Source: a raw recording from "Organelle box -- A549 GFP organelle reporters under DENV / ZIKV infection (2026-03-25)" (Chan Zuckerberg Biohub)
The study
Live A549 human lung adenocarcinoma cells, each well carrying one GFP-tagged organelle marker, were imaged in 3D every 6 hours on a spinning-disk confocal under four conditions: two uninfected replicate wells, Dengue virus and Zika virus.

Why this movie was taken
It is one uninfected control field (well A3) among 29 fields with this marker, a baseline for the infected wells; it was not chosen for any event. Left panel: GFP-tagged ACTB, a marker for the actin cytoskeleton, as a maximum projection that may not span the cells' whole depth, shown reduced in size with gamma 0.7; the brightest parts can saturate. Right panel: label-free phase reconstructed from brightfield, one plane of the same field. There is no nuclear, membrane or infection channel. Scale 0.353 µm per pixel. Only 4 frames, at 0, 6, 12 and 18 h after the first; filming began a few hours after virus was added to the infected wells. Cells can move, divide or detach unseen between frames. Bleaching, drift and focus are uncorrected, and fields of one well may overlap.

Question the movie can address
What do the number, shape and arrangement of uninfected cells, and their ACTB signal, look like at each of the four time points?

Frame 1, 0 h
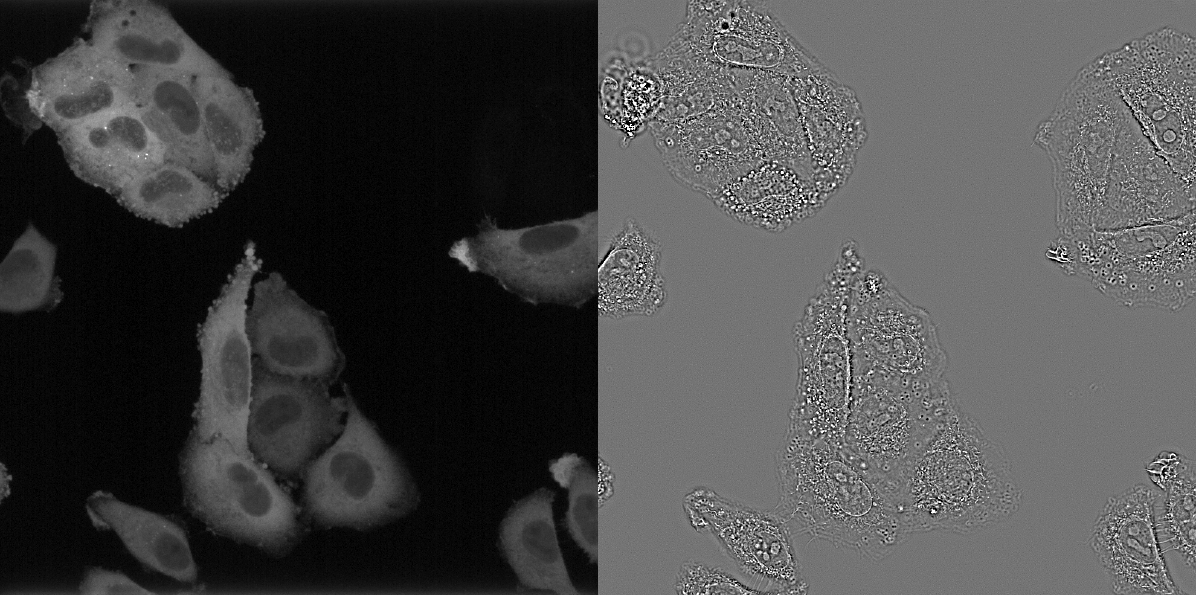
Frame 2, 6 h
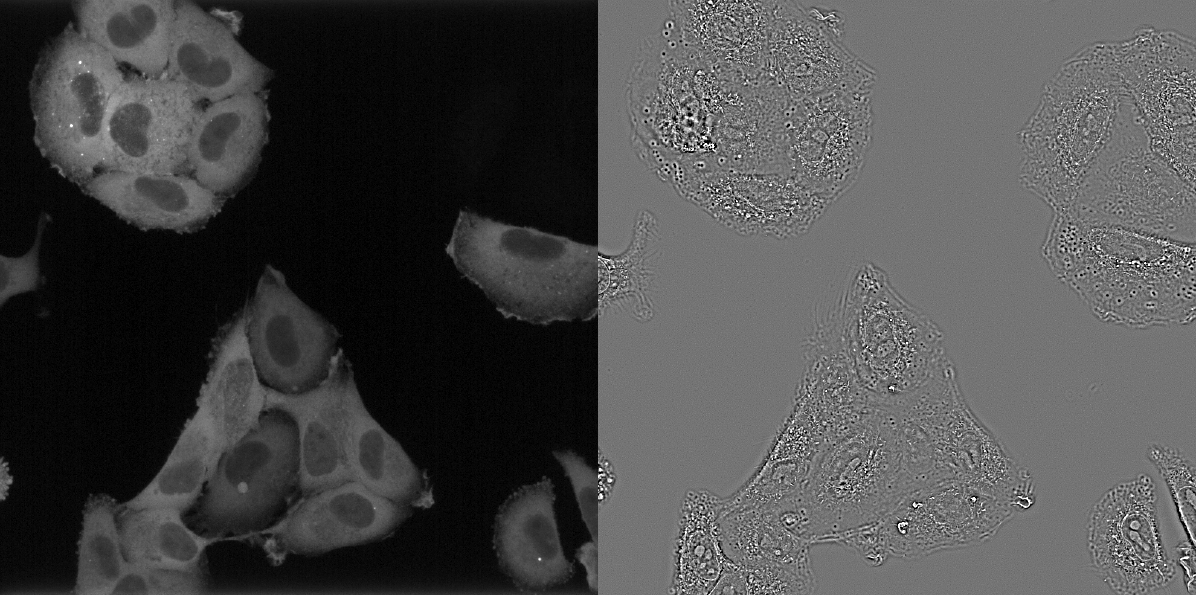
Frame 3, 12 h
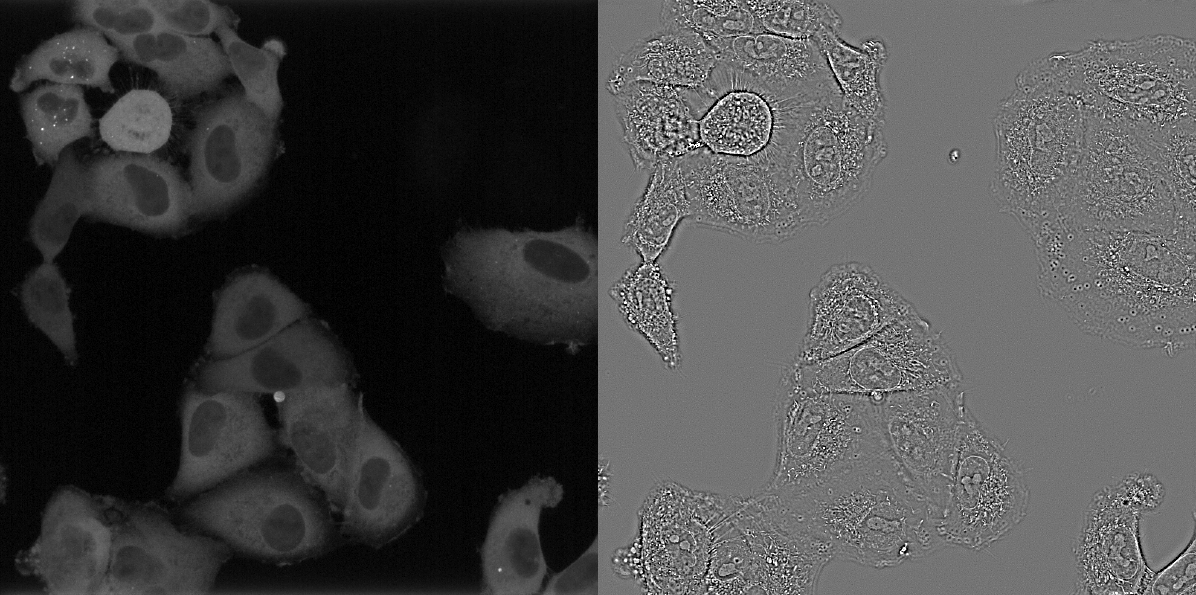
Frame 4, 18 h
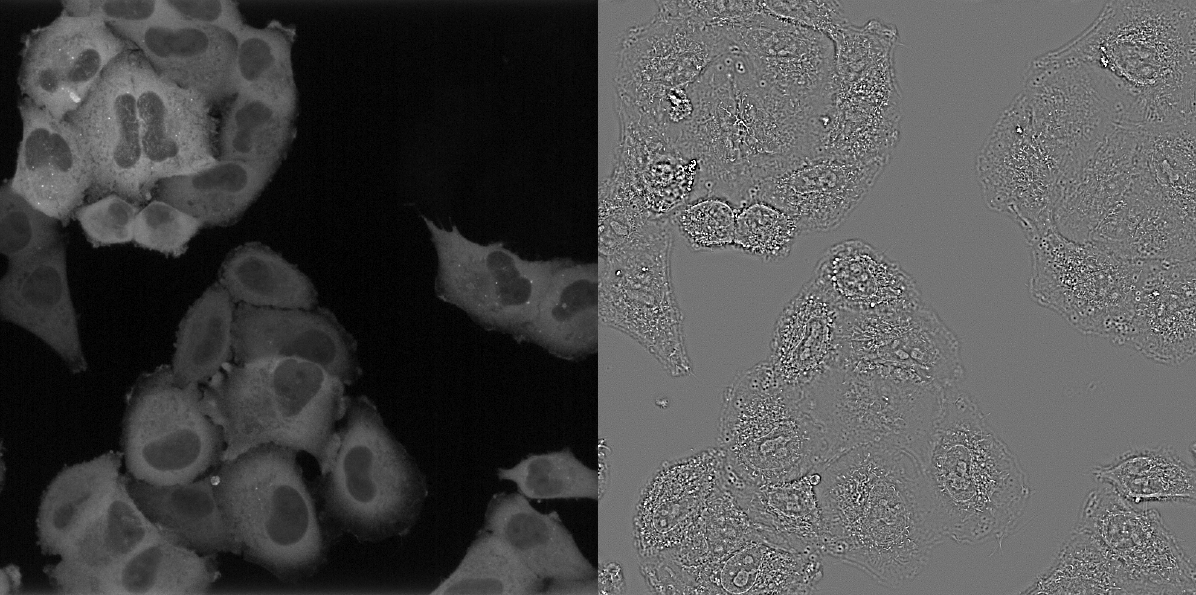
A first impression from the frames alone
Two mirror-image elongated nuclei lie side by side after a mitosis: regressed cytokinesis or tightly overlapping sisters. Seen: a rounded, ACTB-filled cell at 12 h is replaced at 18 h by a broad flat territory of similarly strong ACTB, with two long parallel nuclei that match in shape and outline. Each is about as large as a neighbour's interphase nucleus. A thin ACTB-bearing strip separates them, and a short dark seam extends from their upper ends, but no complete cell border can be followed. Known: failed or regressed cytokinesis leaves mirror-image nuclei in one tetraploid cell, while sisters that respread without separating can look alike. Inference: the sharing of one flat, evenly labelled territory suggests a binucleate cell, and the seam argues for two cells. In an uninfected control this would set a baseline rate of binucleation against which virus-associated multinucleation should be judged.

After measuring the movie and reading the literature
Paired nuclei after division: one cell or two?
In an uninfected dish, a cell caught dividing at 12 h was probably replaced at 18 h by two matching elongated nuclei in what looks like one flat cell, but these images cannot settle whether this is one cell with two nuclei or two tightly pressed sister cells.

The tests that would decide this case, a z-stack or membrane channel and filming through the division, cannot be run on these movies, and the pair is seen only in the last frame. What follows is a leaning from one event.

The observation holds. At 12 h the upper island contains a rounded cell on retraction fibres with two parallel ACTB-excluding plates about 9 µm apart, as in anaphase, and no furrow yet. At 18 h a broad ACTB-rich territory occupies this place and contains two long parallel nuclei, each about as large as a neighbour's. They are similar rather than strictly mirror-image.

One cell or two? ACTB is level on both sides and the strip between the nuclei is no brighter than cytoplasm. Sisters inherit the same ACTB level, so this says little. A dark seam lies above the nuclei, deeper than all 164 fixed positions but matched by 2 of 64 boxes searched with equal effort. Below the nuclei there is no dark seam, only a modest bright ridge and a notch in the outline. These traces fit a border between overlapping edges, or a fold.

Comparable pairs are mixed. Among five followed for at least 6 h, all in infected wells, one probably separated: in DENV_3, separating mitotic sisters are followed by a look-alike pair and then by two cells with a gap. Two appeared to stay paired for 12 h and two were ambiguous. The appearance may therefore hide two cells in some cases and one binucleate cell in others. The seam score did not flag the pair that probably separated, so it cannot classify.

I lean to two apposed sisters (about 55%) over a binucleate cell (about 38%). Lineage is a separate doubt (about 20%): a compact pair just below the territory has no evident 12 h parent and could be the rounded cell's daughters instead, and the nuclei lie at right angles to the 12 h division axis.

A maximum projection can hide a border, so counts of binucleate cells from these images need a membrane check, in controls and infected wells alike. No rate is claimed. Similar pairs were seen in 4 of 5 other movies opened.

The biology is ordinary. Furrow regression (PMC11090133, PMC4891019), binucleate cells in 2D culture (PMC5438690) and daughters respreading into the mother's footprint (PMC7614879) are published. The dataset has no paper. Interest is low.

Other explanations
1. One binucleate cell after failed or regressed cytokinesis, about 38%. For: one outline, level ACTB, no double cortex, 2 of 5 comparable pairs stay together for 12 h. Against: partial seam, ridge and notch; 1 of 5 probably separated. Level ACTB does not discriminate, since sisters inherit the same amount.
2. One deeply lobed nucleus, a fold or a projection artefact, about 7%. Lobed nuclei are common in these fields, but the strip between these two is continuous.
Cross-cutting lineage doubt, about 20%, not part of the sum above: the pair may not descend from the 12 h rounded cell. A compact bright pair with a clear border lies just below at 18 h and has no evident 12 h parent, so the rounded cell could have produced that pair. The nuclei also lie at right angles to the 12 h division axis, which needs a turn of about 90° under either explanation. For the written lineage: position, and ACTB of the central cell (345, 313, 345 linear units at 6, 12, 18 h), though frame brightness varies.

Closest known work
Nearest: PMC11090133 (passages read): human hepatocyte organoids become binucleate by late furrow regression, half an hour to 2.5 h after furrow onset, filmed with membrane and tubulin markers. Same process as the rival; different cells, and with the markers and frame rate missing here.
PMC4891019 (passages read): cytokinesis regression in RPE-1 and LC-HK2 cells after chrysotile; in one case daughters fused after 7 h. Treated cells, not A549.
PMC5438690 (passages read): binucleate cells scored in 2D cultures and spheroids of three lines. Same baseline idea; not A549.
PMC7614879 (passages read): daughters respread along retraction fibres into the mother's footprint. Supports two sisters filling one territory; MCF10A cells.
Searches for A549 or flavivirus binucleation gave no direct match. What would be left as new is only a rate for this reporter line, which is not measured here.

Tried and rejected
Went against my reading: equal-effort seam search gave 2 of 64 for the upper seam and no lower seam; it also missed the DENV_3 pair that probably separated, yet flagged DENV_6 frame 1 (0 of 65), whose fate is ambiguous. An earlier search box for the comparison pairs could catch outer cell edges. The compact lower pair's clear border did not show as a straight-line profile in GFP. The seam score is therefore not a classifier.
Integrated ACTB as proof of lineage: rejected, since a maximum projection does not sum content and frame brightness drifts (lower-island median 139, 148, 112, 124).
Nuclear area: rejected as a discriminator. A likely mother nucleus of 187 µm² at 6 h is followed by sisters of 94 and 99 µm² at 12 h, but nuclei of that group reach 191 µm² by 18 h as cells flatten. Failed outlines (for example the lower pair) were discarded.
Projection: a maximum projection can hide a border between overlapping thin edges, and the reduced size and single phase plane can blur it. It can thus create the look of one shared cell; it could also make a fold look like a seam. It does not create the two nuclei.
No binucleation rate was scored.

